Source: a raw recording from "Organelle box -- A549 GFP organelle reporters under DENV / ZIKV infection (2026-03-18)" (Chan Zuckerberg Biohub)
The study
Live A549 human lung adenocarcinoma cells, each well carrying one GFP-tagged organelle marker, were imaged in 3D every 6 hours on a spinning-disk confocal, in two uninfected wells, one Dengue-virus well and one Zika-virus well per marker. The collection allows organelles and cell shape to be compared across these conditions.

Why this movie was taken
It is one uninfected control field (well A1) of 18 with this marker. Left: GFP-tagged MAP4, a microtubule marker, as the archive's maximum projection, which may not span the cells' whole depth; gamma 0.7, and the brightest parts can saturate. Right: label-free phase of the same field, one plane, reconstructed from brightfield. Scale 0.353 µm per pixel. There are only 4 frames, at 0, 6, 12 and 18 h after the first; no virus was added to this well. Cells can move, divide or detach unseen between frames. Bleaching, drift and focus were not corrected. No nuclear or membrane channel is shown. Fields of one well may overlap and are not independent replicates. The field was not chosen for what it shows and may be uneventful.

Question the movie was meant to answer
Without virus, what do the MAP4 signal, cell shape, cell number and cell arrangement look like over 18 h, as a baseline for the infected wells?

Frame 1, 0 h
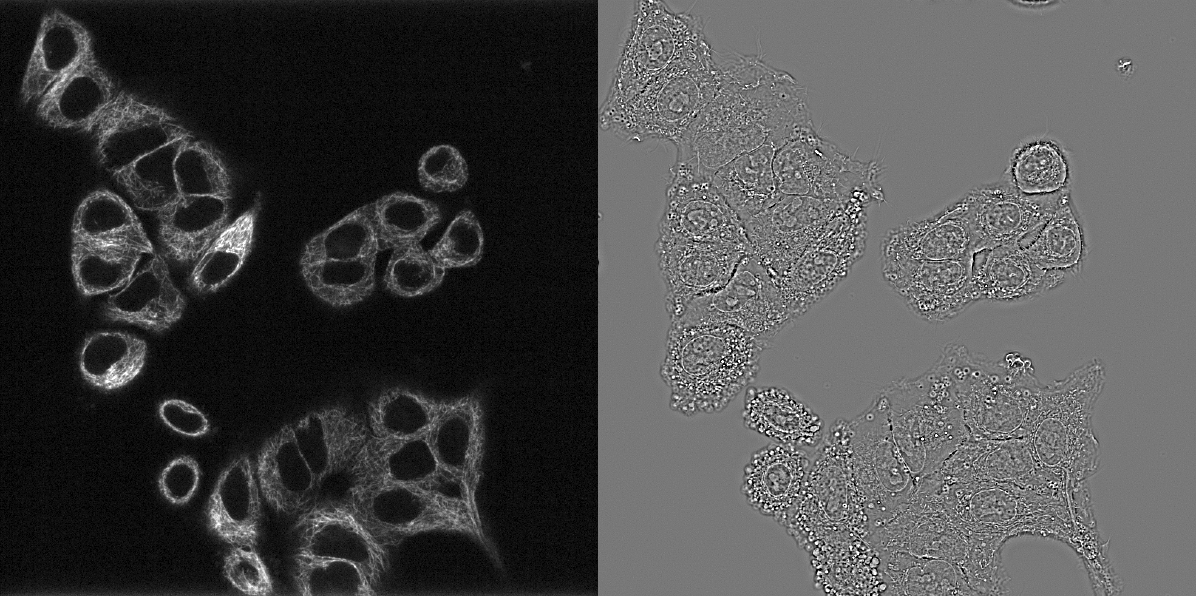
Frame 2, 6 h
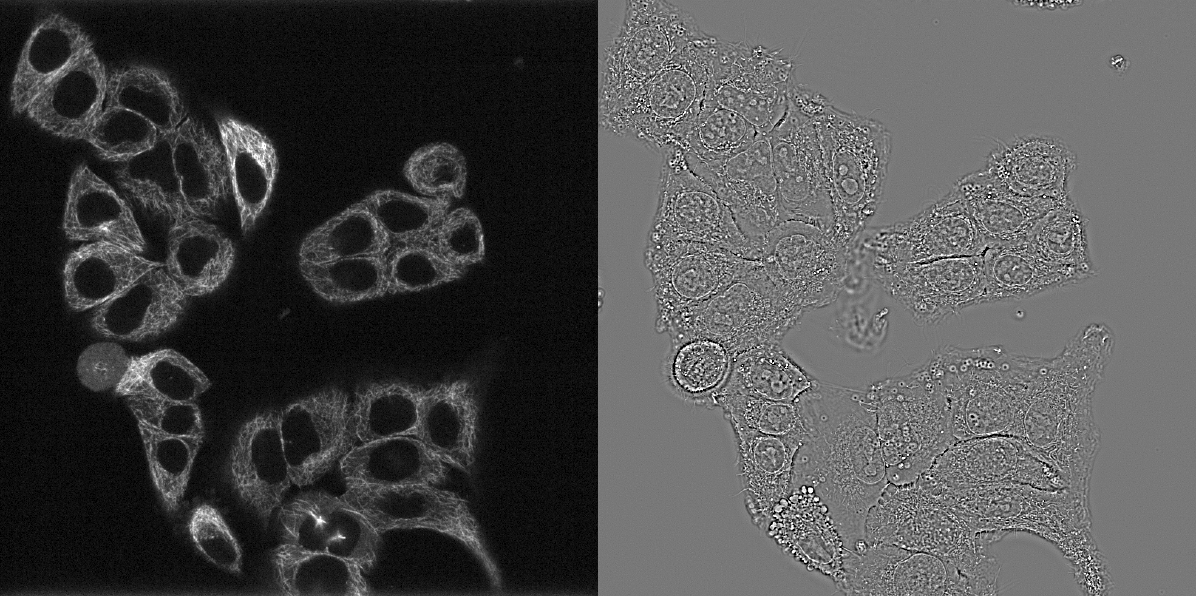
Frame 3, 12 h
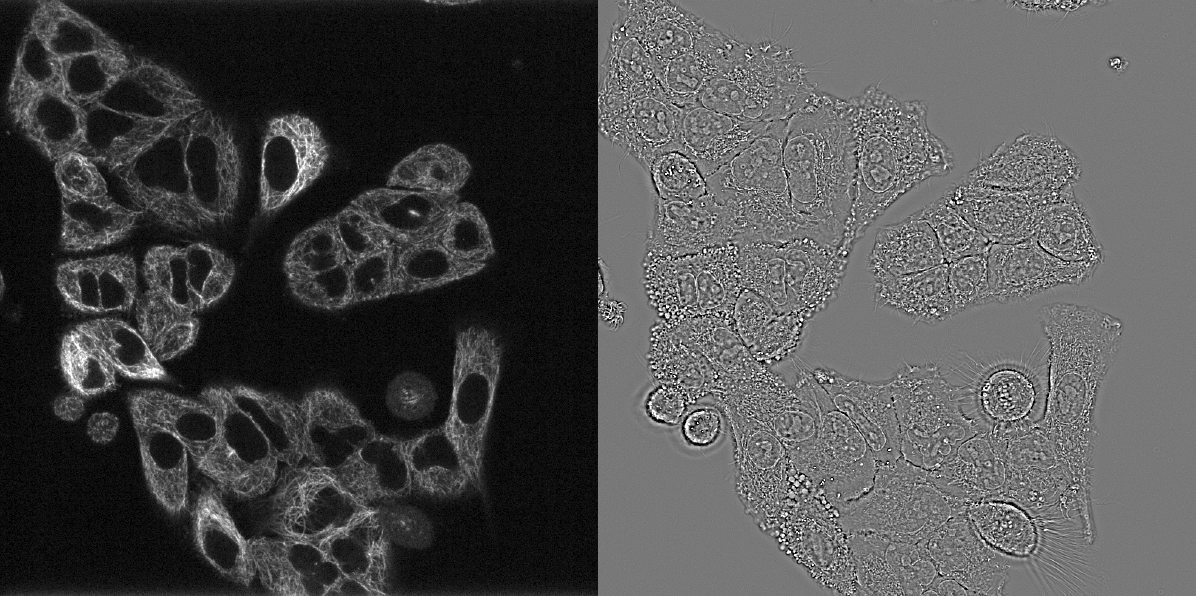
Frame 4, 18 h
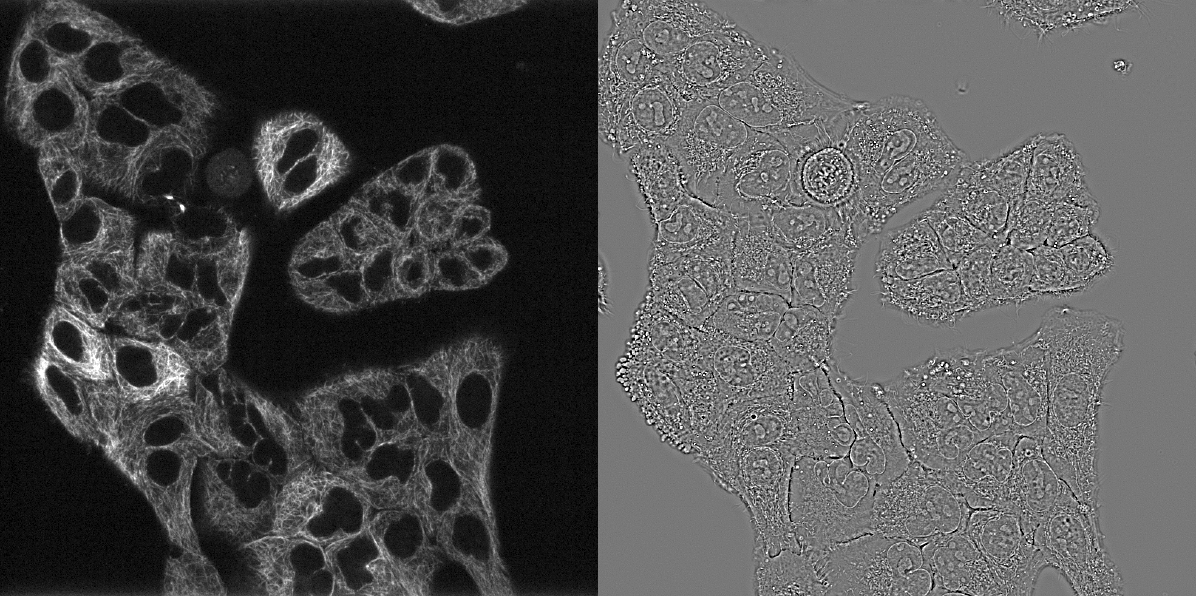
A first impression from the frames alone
Lobed, clustered or multiply perforated nuclear shadows appear in an uninfected field, in both large islands. At 0 and 6 h nearly every interphase cell has one smooth oval MAP4-free nuclear void. At 12 and 18 h several lower-island cells have lobed or clustered voids. At 18 h at least one central left-island cell has several small voids instead of one, which the notes did not report. The change follows the main wave of division, so it could reflect failed cytokinesis, mis-segregation with micronuclei, imaging stress or excess MAP4. Large vacuoles or overlapping sisters would also exclude MAP4, and the cause cannot be decided without DNA. It matters because distorted or multiple nuclei in infected wells could be blamed on virus.

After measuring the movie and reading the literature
Lobed-looking nuclei are common without virus
In one uninfected field of lung cancer cells, 32 of 82 nuclear shadows were bent, notched or lobed at 12 to 18 hours against 10 of 54 earlier, and similar shapes were seen in all three other uninfected fields opened, so a distorted nuclear shadow in these movies is not by itself a sign of infection.

Tagged MAP4 is kept out of the nucleus, so each nucleus is a dark hole in the microtubule network. The first reader saw these holes become lobed after 6 h in an uninfected field.

What counts against a strong reading comes first. A DNA stain and z-stack are needed and are not available. The early frames already hold 10 of 54 lobed holes, so 'nearly all smooth' is wrong. The later rise is local: three other uninfected fields, from two wells, go from 18 of 101 to 40 of 180, no clear change, and none of the three shows it alone. Lobed nuclei are hardly smaller than round ones, and neighbours match in shape at 18 h but not at 12 h.

Within this field the rise is seen: 10 of 54 in the first two frames, 32 of 82 in the last two; in the lower island 5 of 18 and 15 of 25. The direction holds at eight segmentation settings, one just short of significance. Cells recur between frames, and one unblinded observer removed gaps.

Are the lobes nuclear? In several lower-island cells at 18 h, phase shows an envelope-like line following the notches and nucleolus-like bodies inside. Measured, 13 of 16 late lobed holes with testable notches are brighter in phase along the notch than along the smooth outline expected if microtubules only covered a round nucleus. But only 3 of 16 pass a stricter comparison with shifted masks, which also misses one outlined nucleus visible by eye. I put 70% on most deeply lobed late holes being folded nuclei. A maximum projection can lay microtubules or a neighbour over a nucleus and create false lobes; phase is one plane and may be at another depth. The single 'perforated' left-island cell stays undecided.

Cause is untested. Reforming around microtubules at mitotic exit, later bending by crowding, a few faulty divisions, light, or the MAP4 tag all remain possible; frames 6 h apart cannot separate them.

The record has no paper and does not mention nuclear shape. The nearest opened paper reports lobulated HeLa nuclei after YB-1 knockdown and notes that cancer cells can have them. What is left is a descriptive baseline: lobed nuclear shadows occur in four of four uninfected MAP4 fields viewed, with large differences between fields, so such a shape alone should not be read as infection.

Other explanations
Probabilities are judgements, not counts, and overlap.
1. Microtubules crossing a nucleus in the projection, or overlapping sisters: about 25% as the main source of flagged voids (raised, because only 3 of 16 pass the strict phase test). Leading rival for the 1 perforated cell. Against: 13 of 16 late testable voids brighter along the notch.
2. Vacuoles: about 5% as the main source; nucleolus-like bodies and envelope-like lines argue against in the cells viewed.
3. Failed cytokinesis or mis-segregation with micronuclei: possible in a minority; not counted. One or two chained or coiled nuclei at x 220-285, y 395-505 at 18 h with a separate small lobe fit. Needs DNA.
4. Imaging stress: about 10%. No rise clear in 3 other uninfected fields (18% to 22%), a weak test; light dose was not varied.
5. Excess tagged MAP4: about 10%, untested; no untagged cells or other tags available.
6. Segmentation, focus or the choice of field as the source of the late rise: about 25%. Direction survives 8 settings, but the field was picked for this finding, phase focus differs between cells and frames, and the rise is not replicated.

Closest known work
Nearest opened: PMC4350100 (passages). YB-1 knockdown in HeLa gives about 20% lobulated nuclei in G1 through mislocalised microtubules at telophase, reduced by low nocodazole; it states lobulated nuclei are otherwise rare except in aged or certain mobile cells such as myeloid and cancer cells. Same: lobed nuclei, possible microtubule link. Differs: perturbation, DNA stain, HeLa.
PMC7072206 (passages opened): excess TPX2 in RPE-1 gives doughnut nuclei reforming around persisting microtubules. Differs in protein, line and shape.
PMC13327547 (passages opened): progerin-induced lobulation after division; under 3% misshapen without induction. Differs: mutant lamin.
PMC11727787 (passages opened): A549 nuclear area and lamins after actin knockdown; passages read give no lobed-nucleus rate.
PMC516025 (not opened, abstract): cytoskeleton and lobulated HL-60 nuclei.
PMC10620154 (not opened, abstract): light causes mitotic defects.
Left as new: only a descriptive baseline of lobed nuclear shadows for four uninfected fields of this MAP4 line.

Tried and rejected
Automatic counts without gap removal include intercellular spaces; replaced by curated counts. Gaps were removed by one unblinded observer; in other movies only among flagged voids, from thumbnails, leaving possible gaps in the denominators. Neighbour similarity as proof of sister origin: present at 18 h, absent at 12 h, rejected. Small nuclear area as a sign of recent division: no clear difference, rejected. Lineage from the rounded 12 h cell (x 410, y 393) to a mirror-like pair at 18 h: cannot be established. Phase shift test: mostly not passed, and misses a case visible by eye. My earlier statements that septa separate many pairs, that curved nuclei support mitosis, and the 75% figure are withdrawn: the first two were never counted and the last was wrong. No infection effect was tested.

